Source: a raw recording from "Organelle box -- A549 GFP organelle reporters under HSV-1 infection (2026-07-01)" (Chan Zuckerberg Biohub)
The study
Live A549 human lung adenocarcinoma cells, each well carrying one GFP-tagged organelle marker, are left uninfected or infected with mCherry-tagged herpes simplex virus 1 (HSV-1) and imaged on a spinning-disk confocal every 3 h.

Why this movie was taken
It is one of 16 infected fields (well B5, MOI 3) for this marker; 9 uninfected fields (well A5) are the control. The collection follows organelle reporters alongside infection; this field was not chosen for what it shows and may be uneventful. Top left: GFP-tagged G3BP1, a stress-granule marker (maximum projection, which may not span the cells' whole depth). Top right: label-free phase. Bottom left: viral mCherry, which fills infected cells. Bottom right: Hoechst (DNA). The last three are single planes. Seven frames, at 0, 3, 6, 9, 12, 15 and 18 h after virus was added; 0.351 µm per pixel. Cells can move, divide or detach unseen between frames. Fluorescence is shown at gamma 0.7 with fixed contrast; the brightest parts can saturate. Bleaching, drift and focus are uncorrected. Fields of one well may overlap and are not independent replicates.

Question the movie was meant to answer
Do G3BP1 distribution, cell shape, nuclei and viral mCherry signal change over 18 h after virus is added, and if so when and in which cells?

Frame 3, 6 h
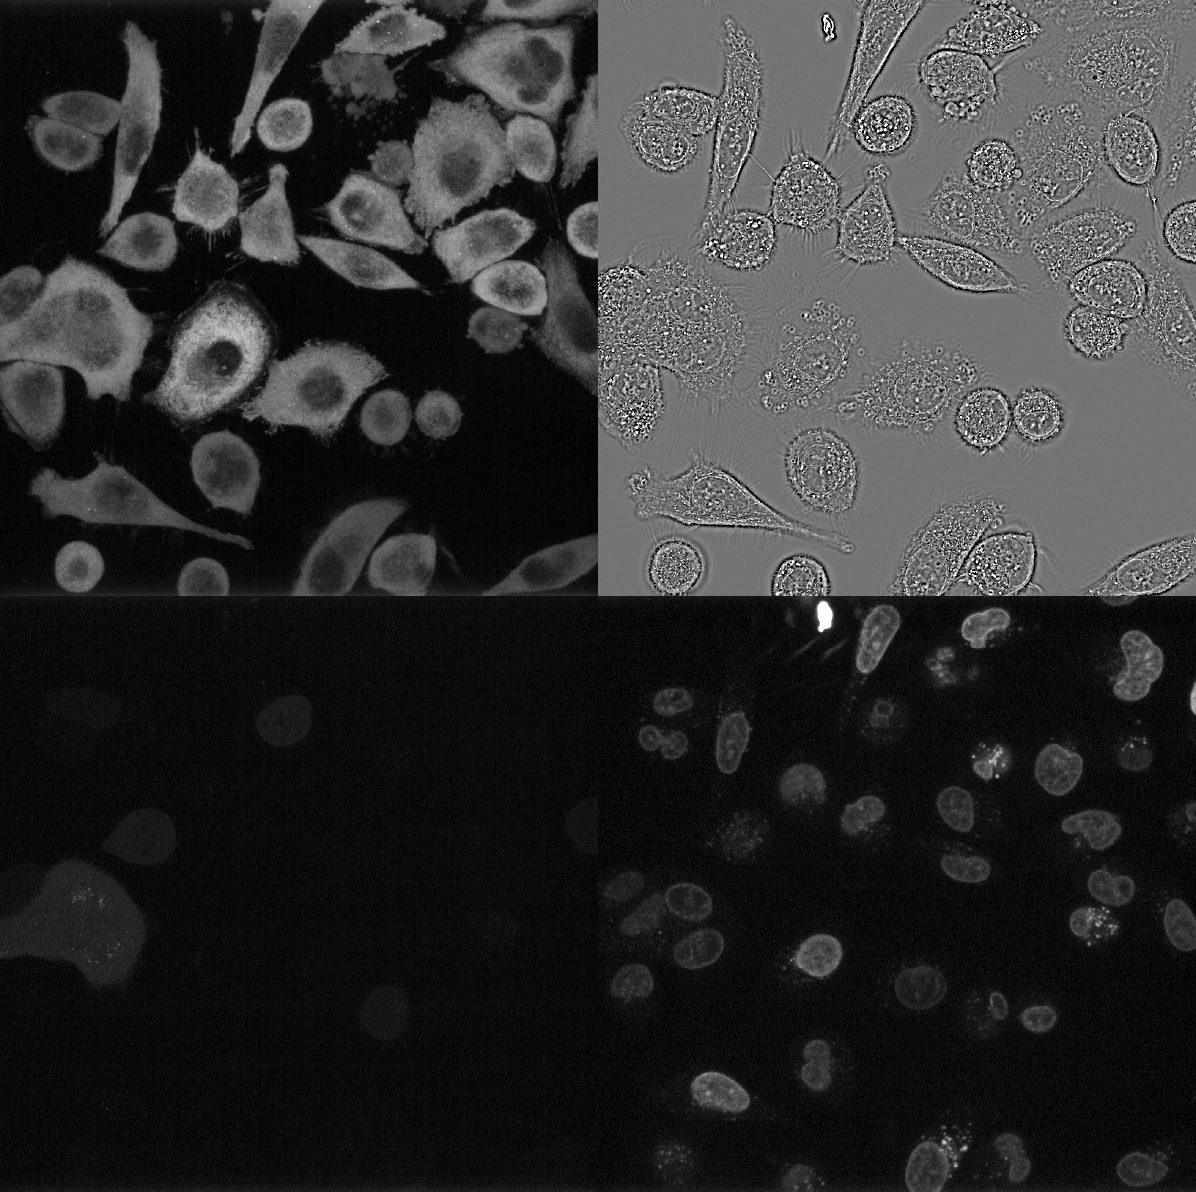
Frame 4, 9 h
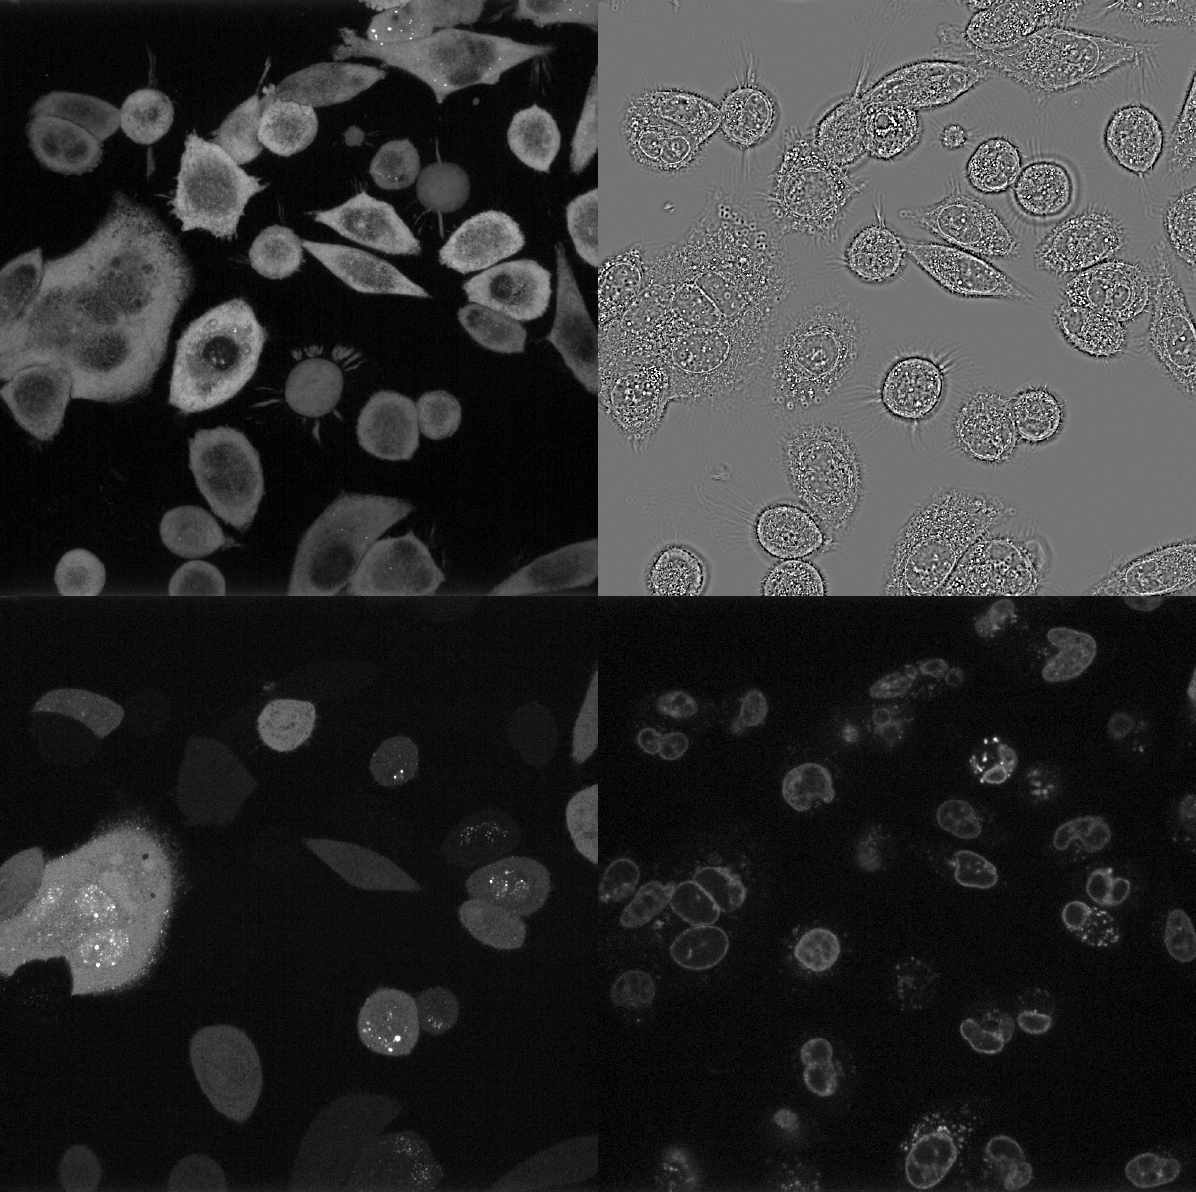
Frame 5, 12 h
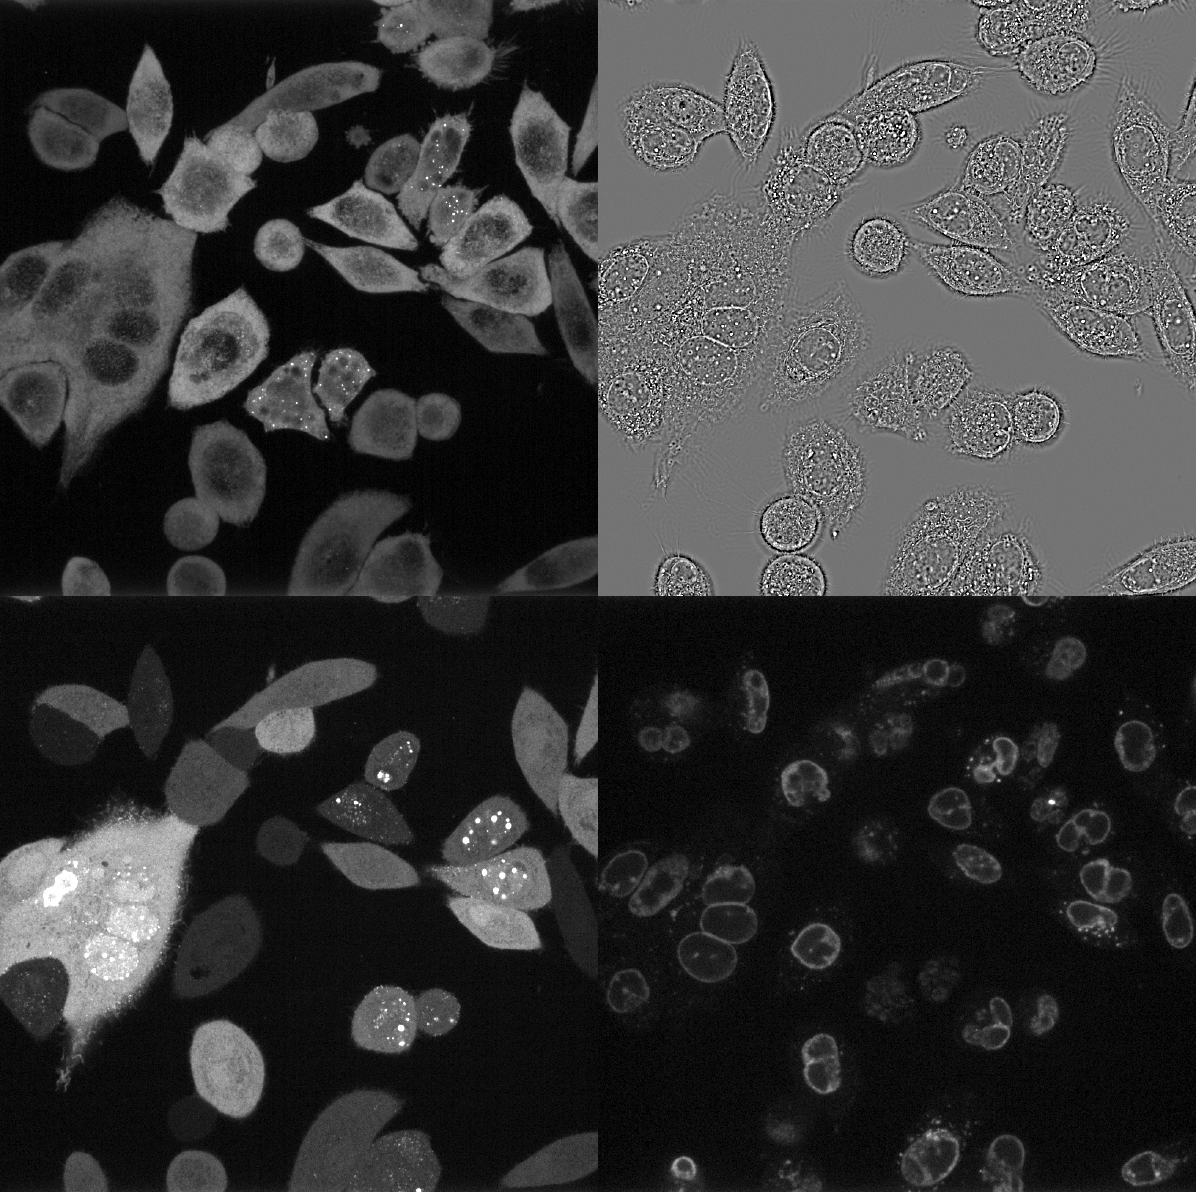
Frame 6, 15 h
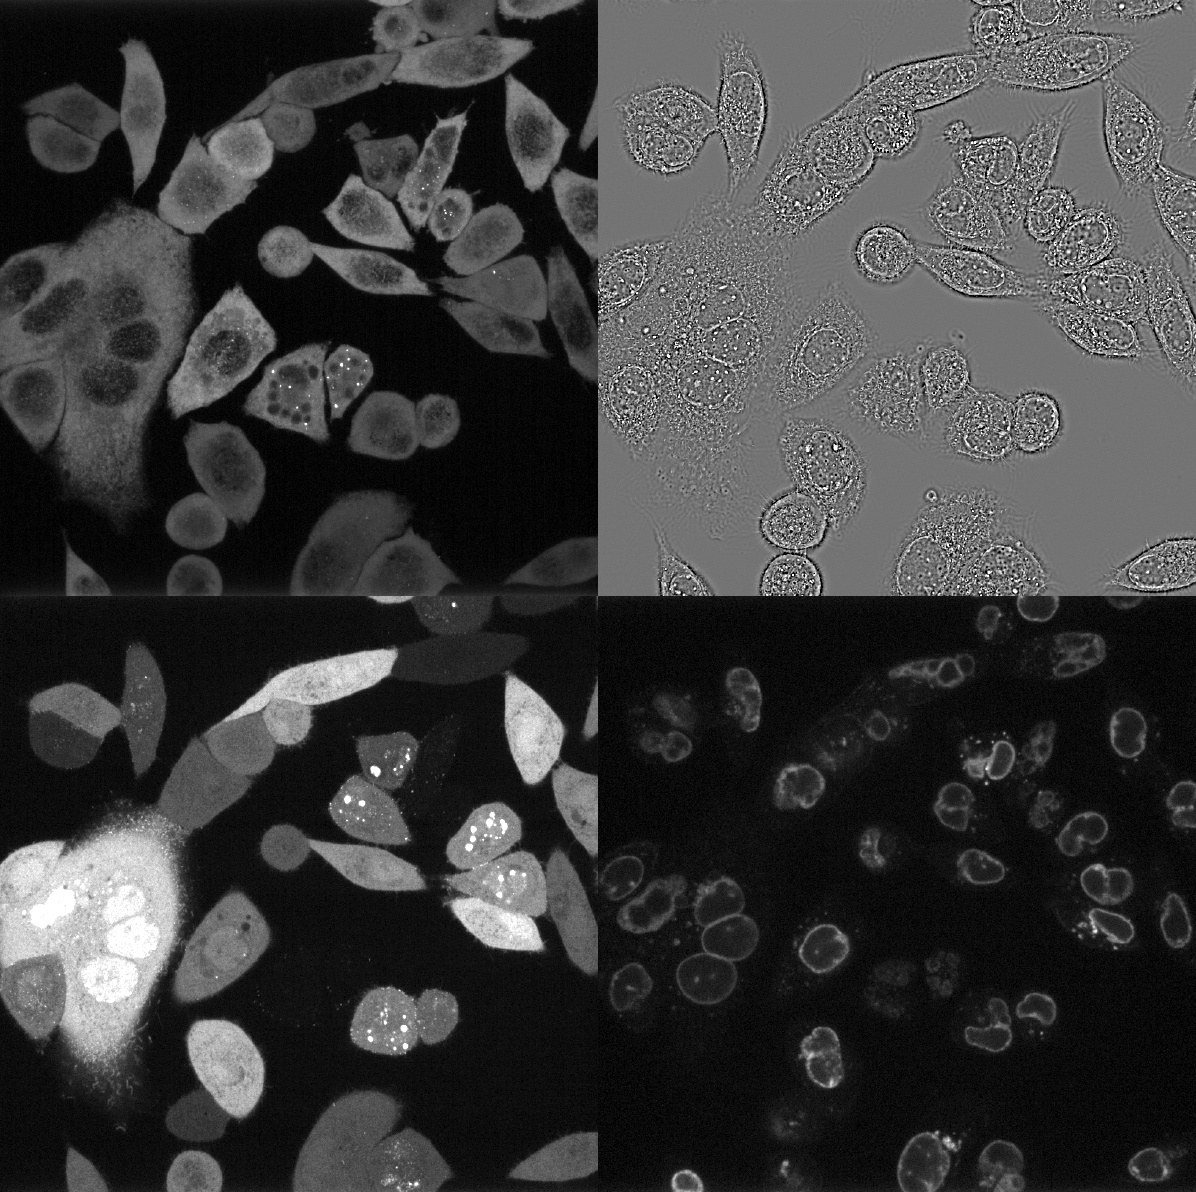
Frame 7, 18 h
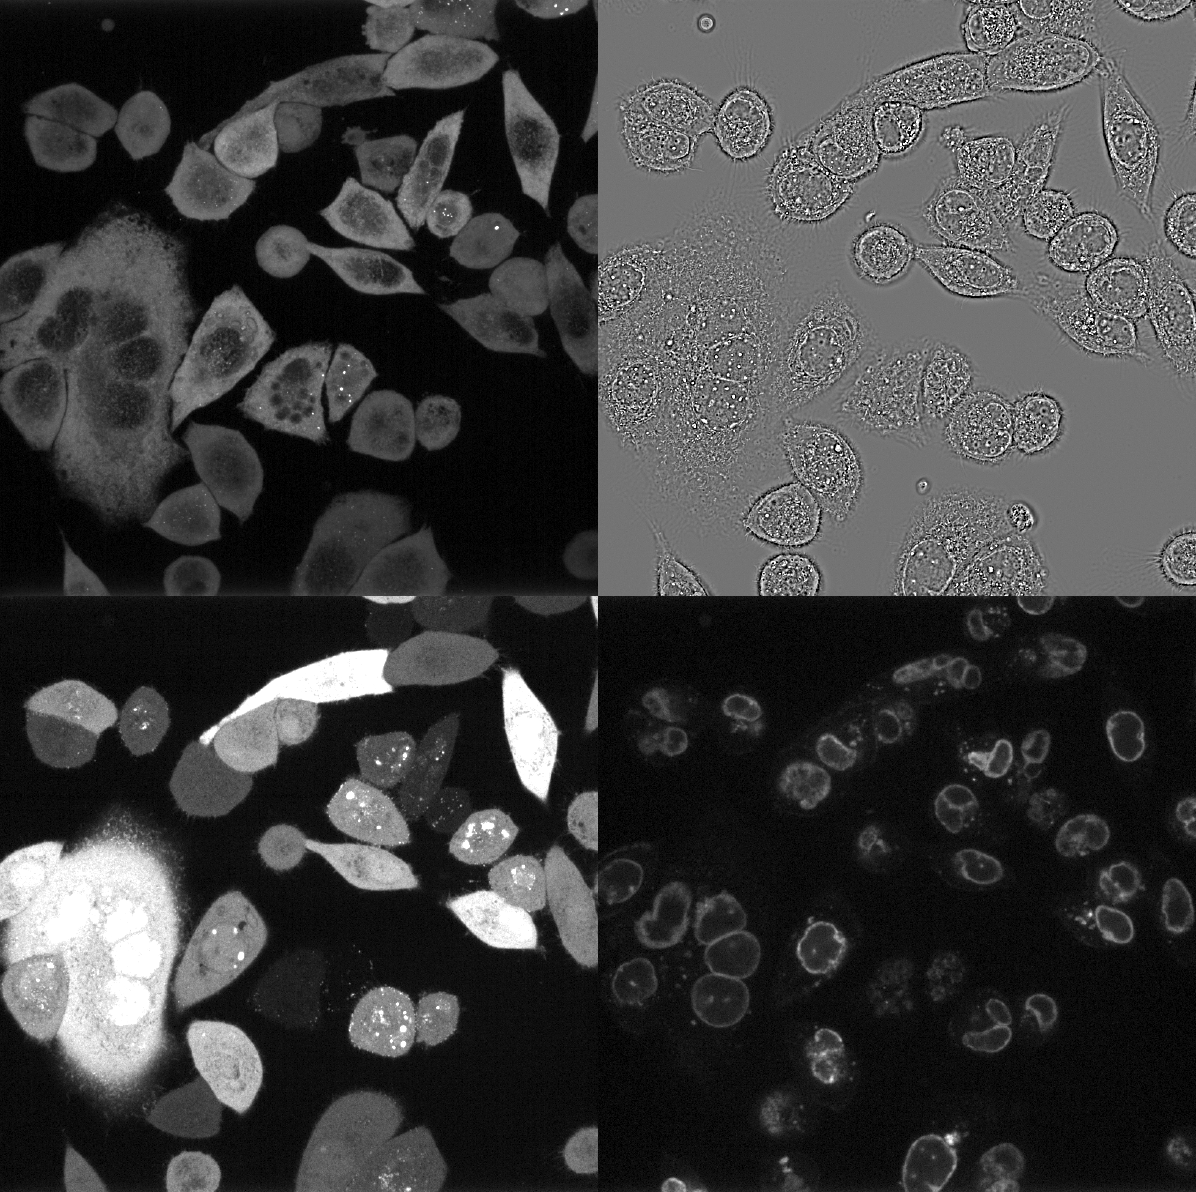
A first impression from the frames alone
Two mCherry patterns persist: nuclear foci at modest total signal, or very bright cell-filling signal without prominent foci. Several cells already have bright nuclear foci at 9-12 h while their cytoplasm is dim and keep them to 18 h. The oval lower cell and the elongated upper cell become much brighter without prominent foci. Since foci occur at low total mCherry and are lacking at high total mCherry, a single progression set by expression level does not fit well. Cells could differ in capsid assembly, in nuclear import of the tagged product, or by carrying recombinant or defective genomes. The tag's identity is not stated, and bright diffuse signal or a single plane may hide foci.

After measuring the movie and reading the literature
Infected cells show dotted or smooth viral red
In one well of cells infected with red-tagged herpesvirus, nuclei of similar background brightness differ: at 18 h, 27 of 72 held strong red dots, 32 were smooth and 13 were in between; why is untested, and the brightest cells are too saturated to judge.

Untested first: the record does not name the tagged protein, and there are no mCherry z-stacks, capsid stain or sequences, so no cause is shown. All infected fields come from one well.

HSV-1 builds capsids in the nucleus, so a fluorescent particle protein can appear as free protein, nuclear assemblies or aggregates, or particles outside the nucleus. The reader reported lasting foci at modest signal versus very bright smooth filling.

What is seen: at 18 h, among 72 nuclei of middling brightness in four fields, 27 have strong foci, 32 are smooth and 13 are intermediate. Two cells at the same diffuse level and time differ 18-fold in spot strength. All three other infected fields opened show both kinds; an uninfected field has 0 of 96 nucleus-frames with spots. Contrast forms a mode with a long tail, so 'two patterns' is a convenient division.

What must be narrowed. The brightest cells saturate: foci added in software to the upper-right spindle cell and to its bright counterpart in the right cluster at 15 h were not recovered, although they were in four smooth cells up to about 0.58. For those two, only 12 h counts. 'Dim with foci, bright without' is weak: my strict score divides by brightness and so favours dim nuclei; with a looser score focus nuclei are brighter at 12 h and equal at 18 h, and absolute spot strength rises with brightness in every field. Persistence holds for some: of 76 tracks, 9 keep foci and 17 stay smooth for at least 6 h; one goes from smooth to foci and one the other way.

The reader is therefore right that expression level alone does not set the pattern, since equal brightness gives different patterns, but not that foci require low signal. Outside the nucleus, puncta occur in about 18 of 30 focus cells and 3 of 31 smooth ones at 18 h; unsegmented nuclear lobes could contribute, and the check farther from nuclei was not run.

mCherry is a single plane, not a projection. Downsizing can erase single capsids, clipping hides foci in bright cells, and one plane can miss them; these could make some smooth cells, but not the foci, nor easily the matched unsaturated pairs.

The best explanation, an inference, is a particle-incorporated tag, plausibly VP26, captured to different extents. Mixed genomes and asynchronous progression remain open. The nearest paper, PMC3432071, already shows nuclear aggregates in a fraction of cells with tagged VP26; it links them with fewer cytoplasmic capsids, opposite to the puncta here. What is left as new is modest: tracked smooth nuclei beside focus nuclei of similar brightness.

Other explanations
1. Mixed virus genotypes or defective genomes, some cells making a soluble red product. About 20%, untested (needs sequencing). For: smooth cells mostly lack extranuclear puncta too. Against: 13 of 72 intermediates, one smooth-to-focus track, and MOI 3 should mix genomes in many cells.
2. One asynchronous progression (grains, foci, bright diffuse). About 20%. For: some cells go from foci to bright, including the multinucleate cell and cells in B5_2, and one goes smooth to focus; but loss of foci at high signal may be masking. Against: 17 of 76 tracks stay smooth and 9 stay focus for at least 6 h; different orders occur.
3. Display, saturation or focal plane as the whole cause. About 5%; it does explain the brightest cells at 15-18 h. A single plane may miss foci, but at 12 h in-focus smooth nuclei sit beside focus cells with 5-10 relative foci in one section.
4. Low expression causes foci. Not supported: brightness overlaps, no difference at 9 h, and the direction changes with the score. Foci draining the diffuse pool is possible.

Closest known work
Nearest: PMC3432071 (opened), HSV-1 with tagged VP26. Same: cells differ (none / single / grainy / aggregate); nuclear aggregates in 25% of nuclei at 6 h and 70% at 10 h with GFP-VP26; depends on tag, cell type and stage. Differs: Vero cells, fixed, other tags; the passages read report no bright smooth class followed over time. It links aggregates with fewer cytoplasmic capsids, opposite in direction to the puncta here. Left as new: live tracking of smooth nuclei for 6-9 h beside focus nuclei of similar brightness, and the puncta association; both small.
PMC5977239 (opened): VP26-mNeonGreen HSV-2; some rounded cells show whole-cell fluorescence without distinct spots, a partial precedent for the smooth class.
PMC12153267 (opened): single-cell heterogeneity of late Us11; capsid maturation only above a late-protein threshold. No foci; the threshold idea would favour assemblies in brighter cells.
PMC4664988 (opened): review; VP26 is the common capsid tag, with variable incorporation.
PMC7948757 (opened): strong asynchrony of staged HSV-1 reporters.
PMC12716837 (opened): eYFP-VP26 punctate in infected cells.

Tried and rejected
Whole-cell segmentation over-split cells; hand-placed nuclear discs and Hoechst nuclei were used instead. The loose count (>=2 relative foci) also flagged weak, dim nuclei, and its brightness link changed sign between times; its results are reported because they go against the reader's 'dim with foci' wording. A rim/core Hoechst index did not separate the classes (p 0.08-0.96) and flagged only 2-5 nuclei although many rings are visible, so it was insensitive; chromatin margination is by eye only. Foci showed no consistent relation to Hoechst or GFP in four cells. Not run: puncta far from nuclei, field-by-field puncta counts, a formal bimodality test.

